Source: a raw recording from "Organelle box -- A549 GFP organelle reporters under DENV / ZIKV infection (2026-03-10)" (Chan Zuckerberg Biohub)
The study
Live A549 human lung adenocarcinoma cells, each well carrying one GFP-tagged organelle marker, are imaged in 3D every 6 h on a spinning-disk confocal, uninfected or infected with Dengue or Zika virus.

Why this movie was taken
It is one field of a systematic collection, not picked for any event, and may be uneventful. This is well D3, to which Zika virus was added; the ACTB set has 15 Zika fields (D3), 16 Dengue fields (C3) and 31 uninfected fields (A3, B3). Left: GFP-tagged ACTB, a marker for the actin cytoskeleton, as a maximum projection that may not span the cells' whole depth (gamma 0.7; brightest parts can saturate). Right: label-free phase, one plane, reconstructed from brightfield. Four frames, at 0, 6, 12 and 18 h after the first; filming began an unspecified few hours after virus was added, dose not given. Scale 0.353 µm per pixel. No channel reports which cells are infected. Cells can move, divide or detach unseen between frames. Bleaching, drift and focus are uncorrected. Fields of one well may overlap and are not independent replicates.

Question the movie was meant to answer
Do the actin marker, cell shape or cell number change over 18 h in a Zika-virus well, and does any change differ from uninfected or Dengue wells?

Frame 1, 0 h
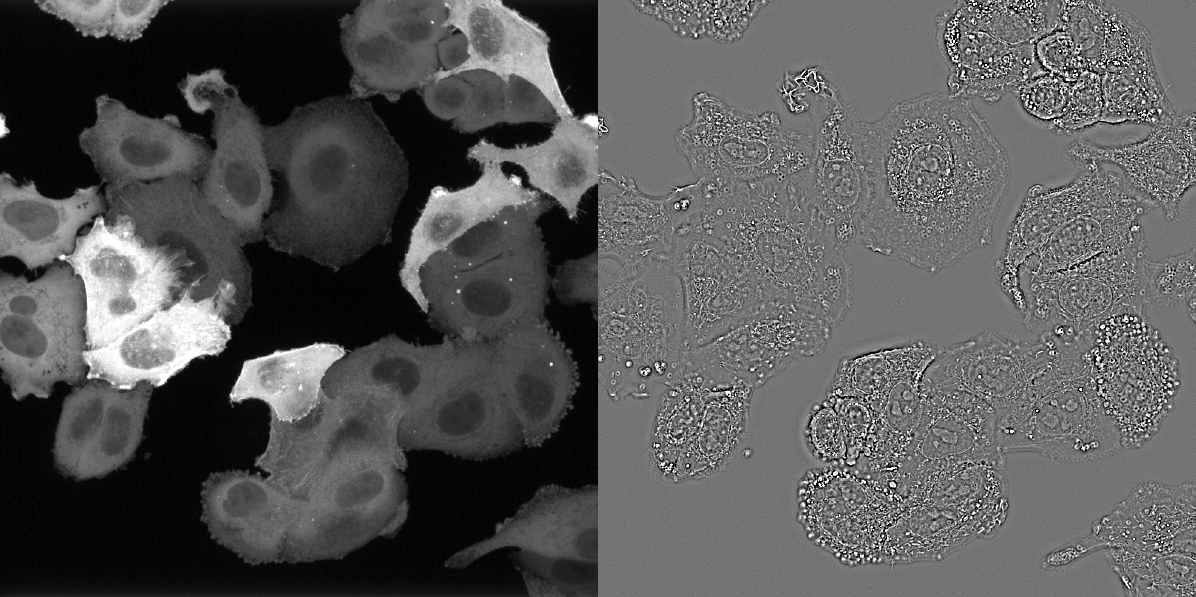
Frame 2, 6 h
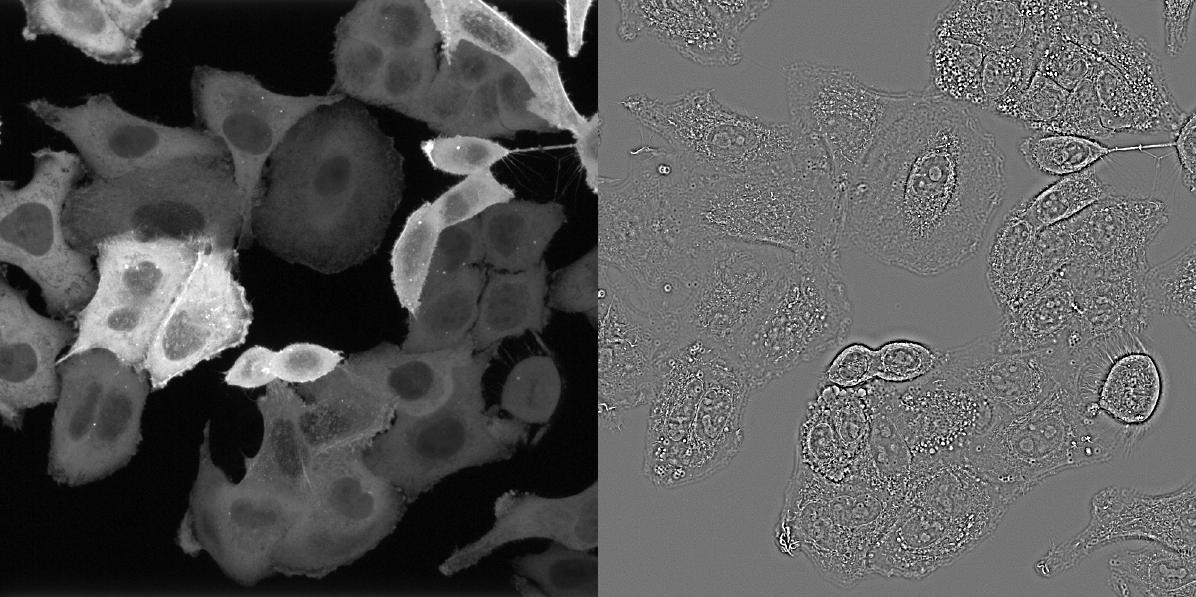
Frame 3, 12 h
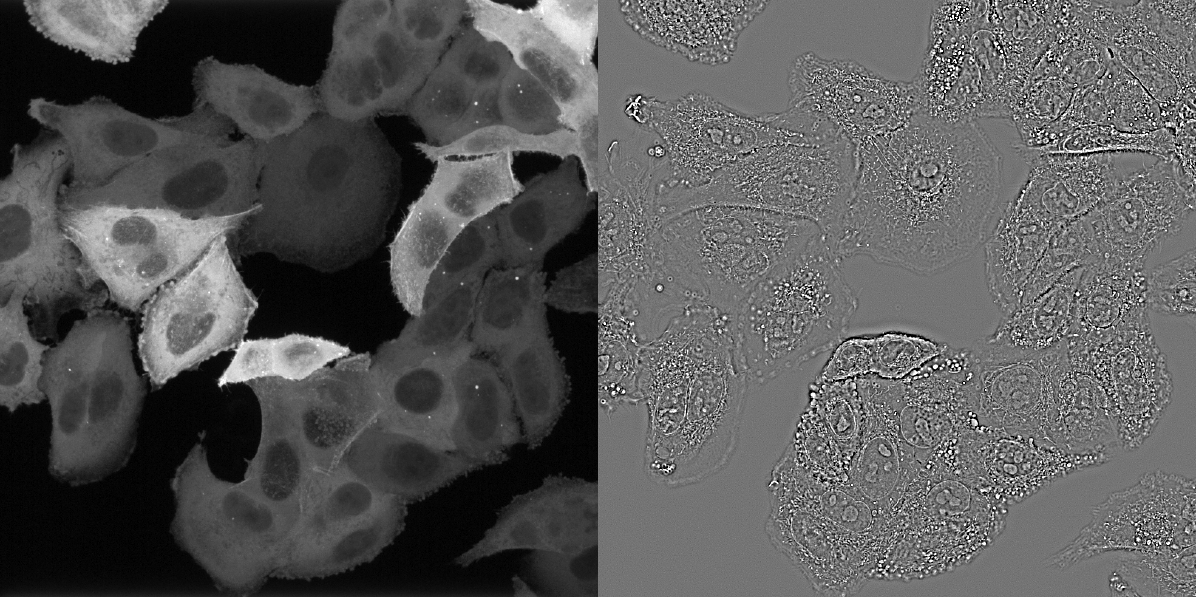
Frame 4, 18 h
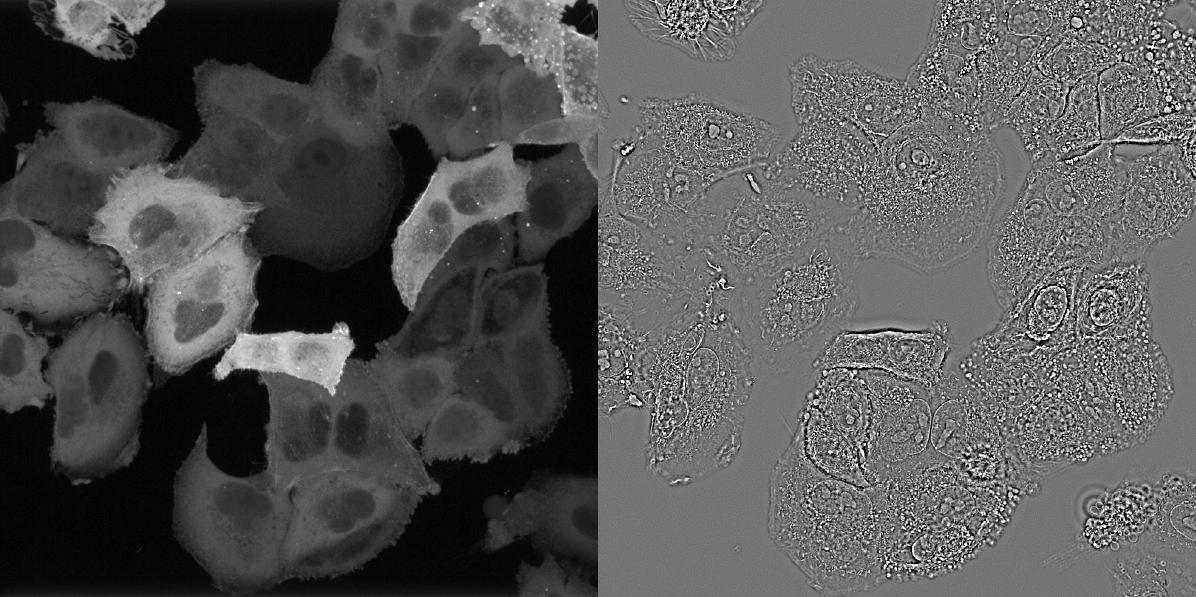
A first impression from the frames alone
Thread-like actin-free channels appear longer at later times, possibly a negative image of mitochondria. Seen: these cells show mainly small dark spots at 0 h, short dark threads at 6 h, and long wavy dark threads at 12 and especially 18 h. Known: diffuse actin is excluded from organelles, so mitochondria or ER can appear as shadows, and flaviviruses are reported to alter mitochondrial length in either direction depending on virus and cell. Inference: the threads may be mitochondria that are elongating or becoming more visible as the cell thins. The actin marker may thus carry an unplanned organelle readout. Whether the same cell is shown in each frame is not certain.

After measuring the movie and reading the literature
Dark threads in actin cells: probably organelle shadows
Dark threads in the glowing cytoplasm of a cell at the edge of this field are real at 12 and 18 hours and may be shadows of mitochondria, but whether they grew cannot be told, and nothing here ties them to Zika virus.

What cannot be tested comes first: there is no organelle label, single z-plane or infection marker, and cells are seen only every 6 h. Of the checks that could be run, automatic thread length did not rise with time, and only 1 of 20 traced threads had a clear counterpart in phase.

What is seen is narrower than the original note. In the upper left cell at 12 h and a left-edge cell at 18 h, wavy dark threads cross the GFP-actin cytoplasm. Random paths in these regions met a thread criterion in 19.3 and 11.7 % of tries, against 5.0 and 2.7 % with contrast inverted. In the regions examined at 0 and 6 h the figures were 3.7 against 2.3 and 12.3 against 14.0 %. Threads are therefore supported in 2 of 4 region-frames. This favours the first reader's sense that they become clearer, and corrects my earlier view that they were established at 0 h. It does not measure length.

Length itself is undecided. Hand traces, unblinded, reach 12.6 µm at 0 h, 8.2 at 6 h, 12.3 at 12 h and 18.1 at 18 h, but the longest and the 0 h ones are faint; the 8 of 21 continuously dark traces span 5.5-12.3 µm. The 0 h region is another cell, and the 18 h cell has two nuclei where one was seen before.

Mitochondria that exclude diffuse actin are the likeliest reading (inference from shape; exclusion is established knowledge). ER, folds or grooves remain possible. The cells with clear threads are stretched or drawn out, so better visibility is my preferred cause, but thickness was not measured.

Nothing ties the threads to Zika. Short dark threads are visible in 2 of 3 uninfected fields. Against my reading, path hits average slightly higher in Zika (6.0 %) and Dengue (5.6 %) than in uninfected fields (4.0 %); ranges overlap, the score also catches vesicles and borders, and each virus has one well. No other opened field matched the main field's late threads by eye.

The maximum projection could create part of this: it fills in dark objects covered by bright cytoplasm, so threads appear only where cytoplasm is thin, can break or join separate objects, and may vary with focus. Gamma, downscaling and dimming (grey 126 to 101) also change visibility. Inversion controls for noise, not for these.

The nearest opened paper, PMC7381349, finds mitochondrial fragmentation in Zika-infected RPE cells; PMC4696832 finds Dengue impairs fusion in A549. What is left as new is incidental visibility only. Deciding needs raw planes, a mitochondrial dye and frequent frames.

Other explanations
(1) True mitochondrial elongation in these cells, any cause, about 0.2. For: threads exceed null at 12 and 18 h but not at 0 or 6 h; longest trace at 18 h. Against: 0 h region is a different cell; non-monotonic lengths; identity at 18 h unsettled; no organelle label.
(2) Virus-caused elongation, about 0.05 (within 1). For: mean path hits are slightly higher in Zika (6.0 %, 8 frames, 2 fields) and Dengue (5.6 %, 4 frames, 1 field) than uninfected (4.0 %, 12 frames, 3 fields); net of inverted 2.7, 3.7 and 1.7 % (computed). Against: ranges overlap (uninfected up to 6.8 %), one well per virus, score is not thread-specific (second Zika field contains vacuoles), length segments do not differ, infection unknown.
(3) ER, surface folds or cell-overlap grooves, about 0.25. For: most traces lack a phase counterpart; some lie near a ruffled edge. Against: wavy, branching, inside the cytoplasm.
(4) Noise: about 0.05 for 12-18 h; quite possible for the faint 0 and 6 h traces.
Round dark spots appear separate: several coincide with bright phase vesicles (a check pictures); not tested spot by spot.

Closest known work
Nearest opened: PMC7381349 (passages): Zika in human RPE cells, labelled mitochondria, 48 h, more fragmentation; it reviews Dengue elongation in Huh-7 and blocked fusion in A549, and notes a report covering two Zika strains (passage cut off). Same: Zika and mitochondrial shape. Differs: cell type, fixed, labelled, opposite direction. PMC4696832 (passages): Dengue impairs mitochondrial fusion in A549; same line, other virus, labelled. PMC10902105 (passages): shadow imaging review; same principle of negative contrast, other subject. Abstract only: PMC7785723 (Zika fragmentation at 24 h, neural cells), PMC7993880 (A549 swollen mitochondria), PMC9640912 (live ER reporter in Dengue), checks. Left as new: at most the incidental visibility of threads in GFP-actin A549 cells; not found in print in checks, but exclusion of diffuse protein by organelles is established knowledge.

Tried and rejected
Hessian ridges: too permissive. Oriented pass in a check: picture only, text missing, no numbers used. Short and long oriented filters on six fields: no Zika- or time-specific excess beyond overlap; the second Zika field at 12 h is the highest, plausibly its vacuoles. Tight and wide cell regions: non-monotonic, borders contaminate. Phase correlation: 0 h r=0.565, 12 h r=0.376, but near vesicles; the per-trace test was null for most. My first draft said threads were already established at 0 h; the added null does not support that, so it is withdrawn. Uninfected tetranucleate cell in un2_14 viewed at four times, by eye only. Four listed movies not opened (limit).

